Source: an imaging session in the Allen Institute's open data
# Visual cortex in a mouse that stopped answering

This mouse had been trained to lick whenever a picture changed. On this day it scored one hit in 320 chances. It ran for about ten minutes, then settled with a small pupil and half-closed eyelids and stayed nearly still for most of the hour while the pictures went on flashing.

The failed task shows what remains of cortical vision as an animal disengages. The excitatory neurons of upper primary visual cortex kept reporting which picture was on the screen. Their signal that the picture had changed weakened within minutes, and at rest they fell into bouts of a 3–4 Hz rhythm. At rest, repeated pictures hardly raised their total activity, because each flash excited some cells and silenced others. The largest bursts of the hour mostly followed the mouse's own eye movements.

## The circuit and the experiment

Layer 2/3 pyramidal neurons receive visual input from layer 4 and the thalamus, combine it with feedback and arousal signals under strong local inhibition, and send the result to other cortical areas. Here 504 of them were imaged 175 µm below the surface, in a patch about 350 by 400 µm, in a four-month-old female mouse. They expressed the slow calcium indicator GCaMP6s. An "event" below is a clear rise in a cell's calcium, probably a short burst of spikes, and "activity" is the summed size of those rises. Many single spikes will have been missed. The neuropil, the mesh of axons and dendrites between the cell bodies, gave a separate view of the network as a whole.

One of eight natural pictures appeared for 250 ms every 750 ms, with grey in between. It repeated several times and was then replaced. There were 325 changes, the first five with free water, and 172 flashes were omitted. The pictures were not the original training set, but the mouse had seen them in seven earlier sessions. Five minutes of grey screen came before and after the task, followed by ten showings of a 30-second film. The tissue began responding 50–80 ms after a picture appeared, as expected for this area. "Running" means faster than 5 cm/s and "rest" slower than 1 cm/s.

All measurements come from this one session. Results from other work are marked as such, and the mechanisms are interpretations.

## From running to rest

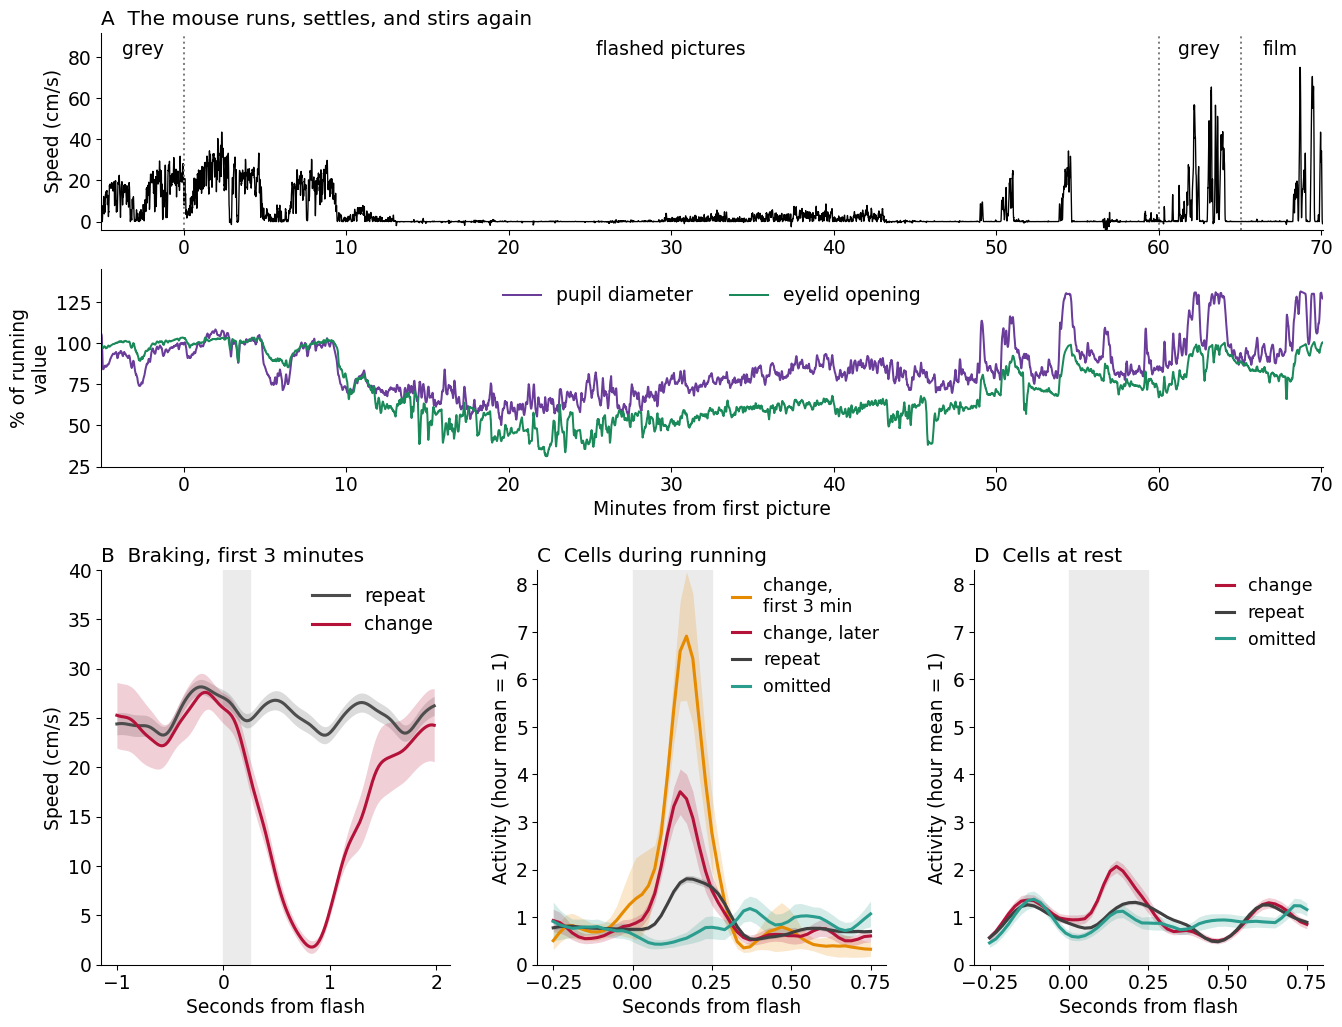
**1. The mouse saw the early changes that it was scored as missing.** In the first three minutes, all 13 changes that arrived during fast running made it brake to less than half its speed, on average from 26 to 4 cm/s within a second (panel B). It braked like this after only 15 of 112 repeated flashes. Nine of the 13 stops came with no water and no recorded lick. The brain also shifted by about 5 µm at these moments, a sign of a sharp body or jaw movement.

The reaction then faded. The mouse braked at only 9 of the 29 later changes that it met at speed. Between minutes 15 and 30 its pupil was 65% of its running diameter and its eyelids were about half open (panel A). Some detection persisted: after minute ten, a small jolt of the brain followed 18% of changes and 9% of repeats.

My guess is that the mouse began by attempting the task, failed to reach or trigger the spout, and gave up when no water came. The spout did register 633 contacts during the hour, but their bouts bore no relation to the timing of the flashes. Low thirst or discomfort could also explain the collapse.

**2. The change signal weakened early, while picture identity largely survived rest.** During running, a new picture evoked 1.8 times the activity of a repeated one in the first 0.3 s (95% interval 1.5–2.2). At rest the ratio was 1.3 (1.15–1.5; panel D). Much of that gap came from the first three minutes, when the ratio was 2.7 (1.8–3.8). In later running it was 1.5 (1.1–1.8), not clearly above the resting ratio, although changes and repeats both evoked more than at rest (panel C). The extra activity peaked at about 150 ms and was gone by the second showing. A pause also refreshed the response of the running mouse: the flash after an omission evoked 1.5 times the usual activity. At rest it evoked 0.9 times.

The cells averaged about 1.7 events per minute in both states, but rates crept up over the hour and most running came early. Within the same stretch of the session, cells were about 40% more active during running. Running also concentrated their activity into the flashes, while at rest more of it fell in the gaps.

Identity held up well. A linear readout of single flashes, tested on separate stretches of the session, named the picture almost without error during running and 97% of the time at rest, against a chance level of 12.5%. It still reached 94% when the eyelids were half closed or more. These scores draw on faint signals, possibly including neuropil, as well as clear events. With clear events alone they were 95% during running and 79% at rest, so rest did cost something.

Other work on this task attributes the change signal to adaptation, possibly depression of the synapses that carry the repeated picture (Hu and colleagues, 2021). A new picture arrives through fresh synapses, and a pause lets used ones recover. In the first three minutes the mouse was still reacting to changes, and most pictures were making their first or second appearance of the day. Either attention or this freshness could have enlarged the signal. Later, low arousal probably weakened responses further, and drooping eyelids and a narrow pupil may have reduced the retinal input.

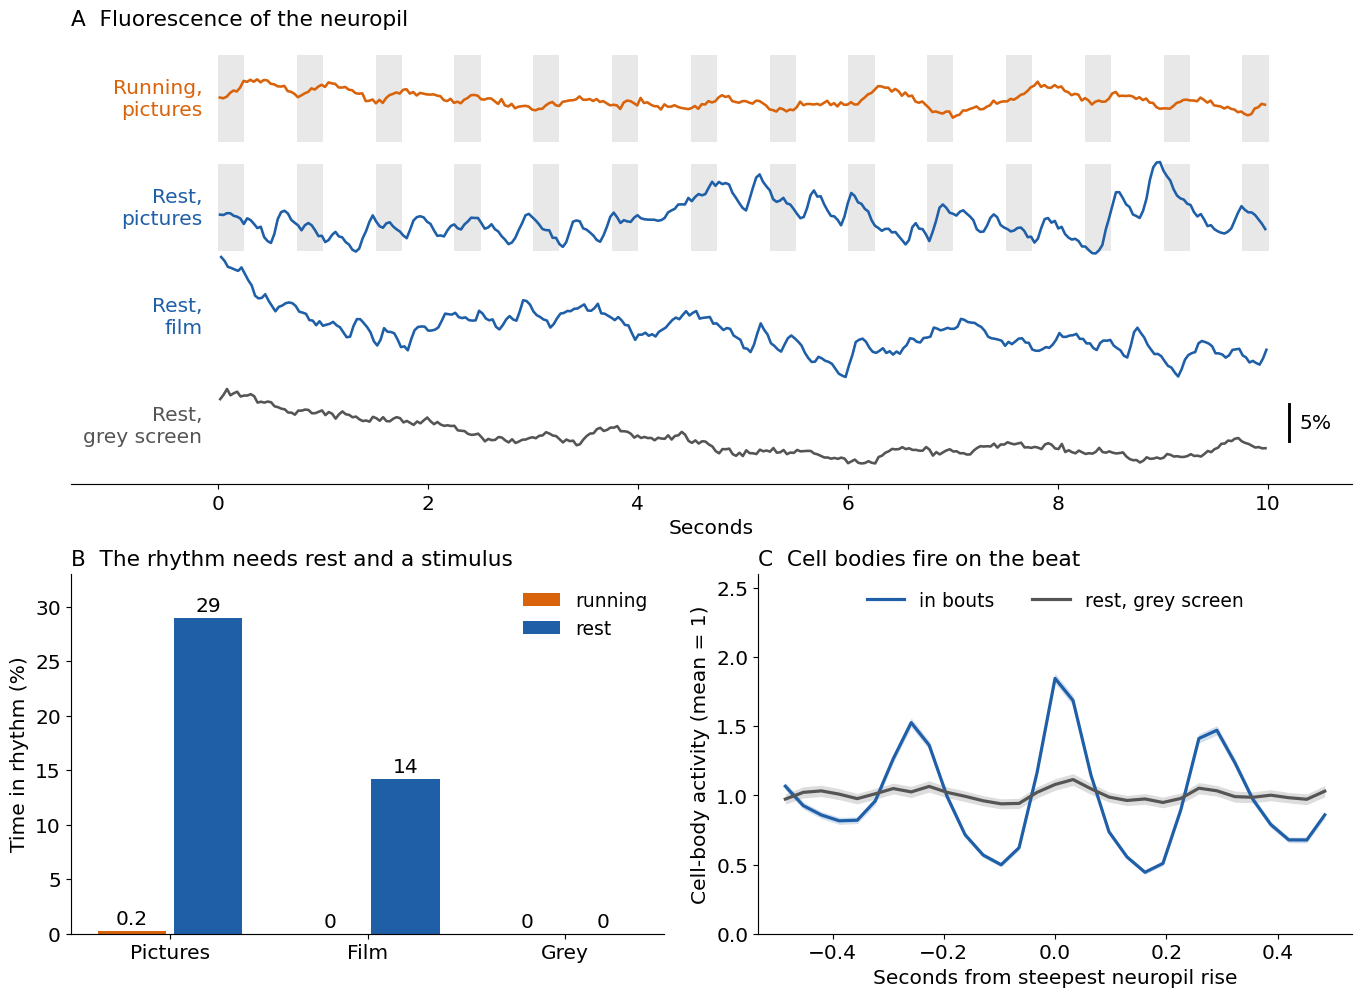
**3. Visual input set the resting cortex oscillating at 3–4 Hz.** The neuropil broke into bouts of waves with peaks about 0.3 s apart, sometimes skipping a beat. A typical bout lasted 1.1 s and the longest 6 s (panel A shows an especially strong stretch). Bouts filled 29% of resting time during the pictures and 0.2% of running time. Opposite corners of the imaged patch rose and fell together, with a correlation of 0.81.

Rest alone did not produce them. There were none in 157 s of rest facing a grey screen, whereas rest during the pictures, at a similar pupil size, was rhythmic 17% of the time. Omitting a single flash cut the amplitude by a third. The rhythm was also more than an echo of the flash schedule, because it filled 14% of resting time during the continuous film. The flashes did influence its timing: at rest, activity dipped about 0.45 s after picture onset and rebounded near 0.6 s, while the screen was blank.

The cell bodies followed the beat. Their activity varied at least fourfold between trough and crest, far more than on a grey screen (panel C). Of 132 cells active enough to judge, 121 were locked to the rhythm, all in the same half of the cycle. Yet only about four cells produced an event on any one cycle, and mean activity inside bouts was 98% of that in the rest between them. The rhythm set when cells fired and left the amount nearly unchanged.

Movement is an unlikely source, since the brain moved less at these frequencies during bouts than between them. Nor did the waves follow a constant 2 Hz ripple, presumably instrumental, that was removed from the recording. Some related indicator-expressing mouse lines have epileptiform discharges (Steinmetz and colleagues, 2017). The small, sparse, stimulus-dependent waves here look unlike those, although no electrical recording was made.

The likely match is the alpha-like 3–5 Hz rhythm of mouse visual cortex, which other work has tied to the loop between cortex and thalamus (Nestvogel and McCormick, 2022). Thalamic cells at low arousal are hyperpolarised and tend to fire rebound bursts after inhibition, so a visual volley could start several cycles of silence and rebound. Such oscillations are reported to reduce visual responsiveness (Einstein and colleagues, 2017). Here, however, pictures were identified equally well after strong and weak oscillation, 97% of the time in both cases. Other studies also find occasional bouts on a blank screen, which this short sample could have missed.

## The cells that prefer a blank screen

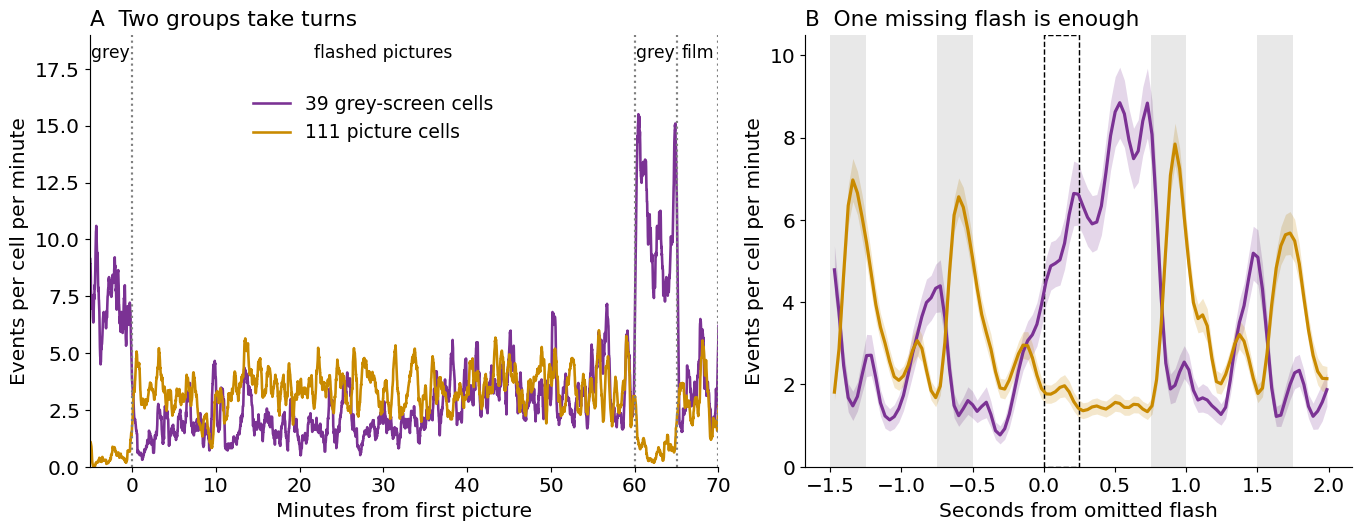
**4. Pictures changed which cells were active more than how active the population was.** The average cell produced 1.5 events per minute on the grey screen and 1.7 during the task. This balance held only at rest: in the running mouse, the start of the pictures raised the rate by about 70%. Behind the averages was an exchange. A group of 39 cells, 8% of the population, was more than twice as active on grey as during the pictures. These grey-screen cells supplied 47% of all events on grey and 11% during the task, although their task rate more than doubled over the hour (panel A). Another 111 well-active cells had the opposite preference.

Omitted flashes, which played no part in defining the groups, showed how fast the exchange is. The grey-screen cells fell to 1.4 events per minute shortly after each picture and recovered to 4.3 by the end of the normal gap. If the next picture failed to come, they kept climbing to 8.3, close to their rate of 9.1 during minutes of grey. The following flash shut them down again (panel B).

Across the whole omitted interval they were nearly three times as active as in a normal one, during both running and rest at least twice as active. Thirty-one of the 39 increased, although five cells supplied half of the events. All eight pictures held the group down, and so did the film. In the population average the effect vanished, with 1.68 events per minute during omissions and 1.69 during repeats.

A cell that fires when an expected picture is missing can look like a detector of prediction error. These cells suggest a simpler account. Their climb began before the picture was due, and they stayed active through five minutes of grey before any picture had been shown that day. Of all 36 cells with a reliable omission response, 27 were more active on grey than in the task, compared with 28% of cells in general. Most are probably tonically driven neurons that visual contrast inhibits and that recover in about a second. This does not rule out a predictive component in a few.

Inhibitory VIP neurons are known to ramp up in a similar way between familiar pictures and during omissions (Garrett and colleagues, 2020). Here the same time course appears in a minority of excitatory cells. They might share an input with VIP neurons or be disinhibited by them, but that is a guess.

## What the eyes do to the cortex

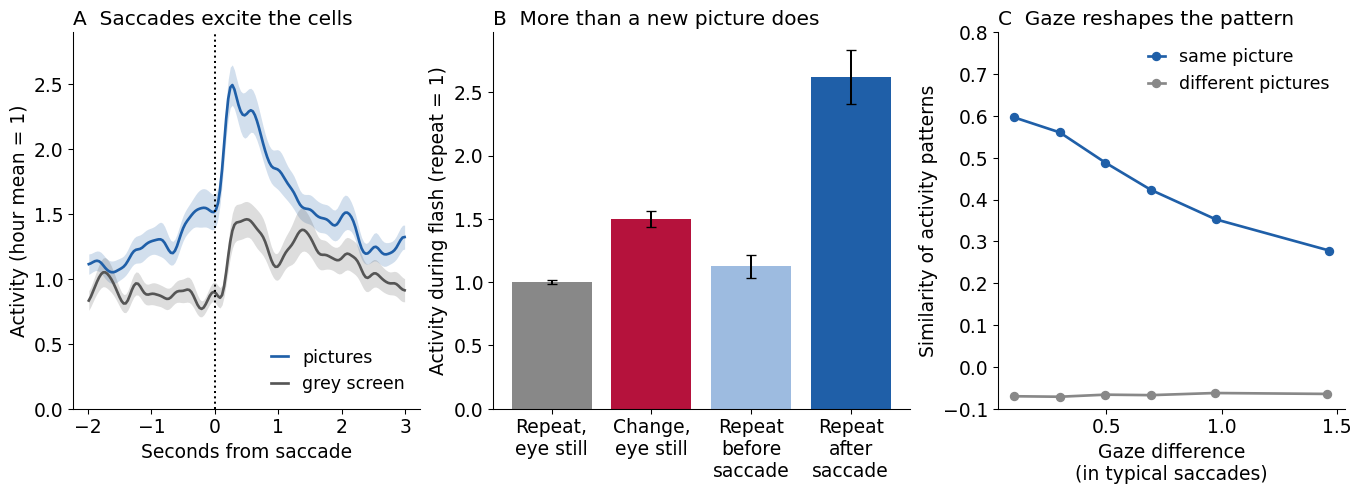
**5. A saccade could drive the population harder than a new picture.** Over the whole session the mouse made 319 clear horizontal saccades, or rapid shifts of gaze. After 91 isolated ones, the next flash of an unchanged picture evoked 2.6 times the usual activity (95% interval 2.2–3.0). A real change with the eye still evoked 1.5 times (panel B). Of the hour's 20 largest population bursts, 15 came within about a second after a saccade, although such moments made up only 6% of the time. The largest recruited 52 cells in half a second.

Saccades accompany arousal, and activity did begin to creep up before them. But the last flash before the saccade evoked only 1.1 times the usual activity. So did flashes with matching pupil dilation, running, eyelid opening and brain movement but no saccade. The advantage over a real change belonged to the quiet animal. Counting all saccades, the ratios were 3.1 against 1.3 at rest, and about 1.8 for both during running.

Two mechanisms probably add together. A saccade moves the picture onto unadapted parts of the retina, so to a small patch of cortex an old picture becomes a new one. There also seems to be a signal that needs no picture. On the grey screen, saccades raised activity 1.5-fold (1.3–1.8). A readout that had learned saccade direction during the pictures identified it on grey 87% of the time. But tiny shifts of the brain revealed the direction just as well (88%), so the cells could be reporting a body movement that accompanies the eye's.

Other work has shown that the pulvinar nucleus of the thalamus sends visual cortex a non-visual signal specific to saccade direction (Miura and Scanziani, 2022). That is one possible source here. The mouse was not in darkness, though, and some cells held their new level for more than a second after the eye landed. They may have been responding to eye position or to the shifted edges of the screen.

**6. The pattern evoked by a picture depended on gaze and barely drifted with time.** Two separate runs of the same picture, viewed from nearly the same eye position, evoked population patterns with a correlation of 0.60. When gaze differed by a typical saccade or more, the correlation fell to 0.30 (panel C). Different pictures gave −0.07.

Time mattered far less. With gaze matched, the correlation was 0.63 for runs less than five minutes apart and 0.58 for runs more than half an hour apart. With gaze shifted, it was 0.28 even within five minutes. Differences in pupil size, eyelid opening and running explained little once gaze was taken into account.

This is what receptive fields fixed to the retina should produce, and it supports the idea that a saccade hands the picture to partly fresh cells. Much of what could pass for an unstable code in this mouse was the eye pointing somewhere else.

## A sparse and scattered population

**7. A few cells spoke at a time, and their neighbours were only slightly like them.** The median cell produced 0.8 events per minute, and the busiest tenth of the cells produced 47% of all events. A typical event raised fluorescence by 19%, and one in a hundred more than doubled it. Events came in clusters: 31% of a typical cell's intervals were shorter than two seconds, against 4% expected from random timing.

About five of the 504 cells produced an event on a repeated flash and seven on a change, against nearly four when the flash was omitted. Even so, 230 cells (46%) distinguished among the pictures by their events, and over 90% did if faint signals are counted. Of the 230, 156 exceeded half their best response for only one picture. The median selective cell produced an event on just 3% of showings of its preferred picture. Only 18 cells did so on more than a quarter. The film drove 121 cells at repeatable moments, and 57 of them were also picture-selective, close to the 55 expected by chance. A cell that ignored eight pictures may simply not have met its stimulus.

Selective cells 20–50 µm apart shared a preferred picture 17% of the time, against 13% by chance, and the excess was essentially gone beyond 50 µm. This fits the largely intermingled layout known in mouse visual cortex. Some of the small excess could be light shared between neighbours.

Activity on the grey screen showed little sign of rehearsing the pictures. Pairs had correlations of about 0.01 whether or not they preferred the same picture, both before and after the task, and at all distances across the patch. Some structure did carry over. Cells that were busy on grey tended to be busy in the task (rank correlation 0.61), despite the exchange described above. The 1% of pairs that fluctuated together most from flash to flash were also four times as correlated on grey as other pairs. Spontaneous and evoked activity thus seem to share each cell's excitability and some common inputs, more than they share picture preference. Ten minutes of such sparse activity could hide weak ensembles.

## What this suggests

In this mouse, layer 2/3 held a sparse, retina-centred description of the screen that lasted through an hour of disengagement. In the running animal, pictures raised activity and gathered it into the flashes, and new pictures stood out most in the opening minutes. In the resting animal, pictures mainly changed which cells fired and when, plausibly because local inhibition offset the added excitation. Activity was then partly timed by an internal rhythm, and a movement of the eyes roused it more than a change on the screen did. Because the mouse passed from alertness to rest essentially once, arousal, motivation, eyelid closure and growing exposure to the pictures cannot be fully separated as causes.

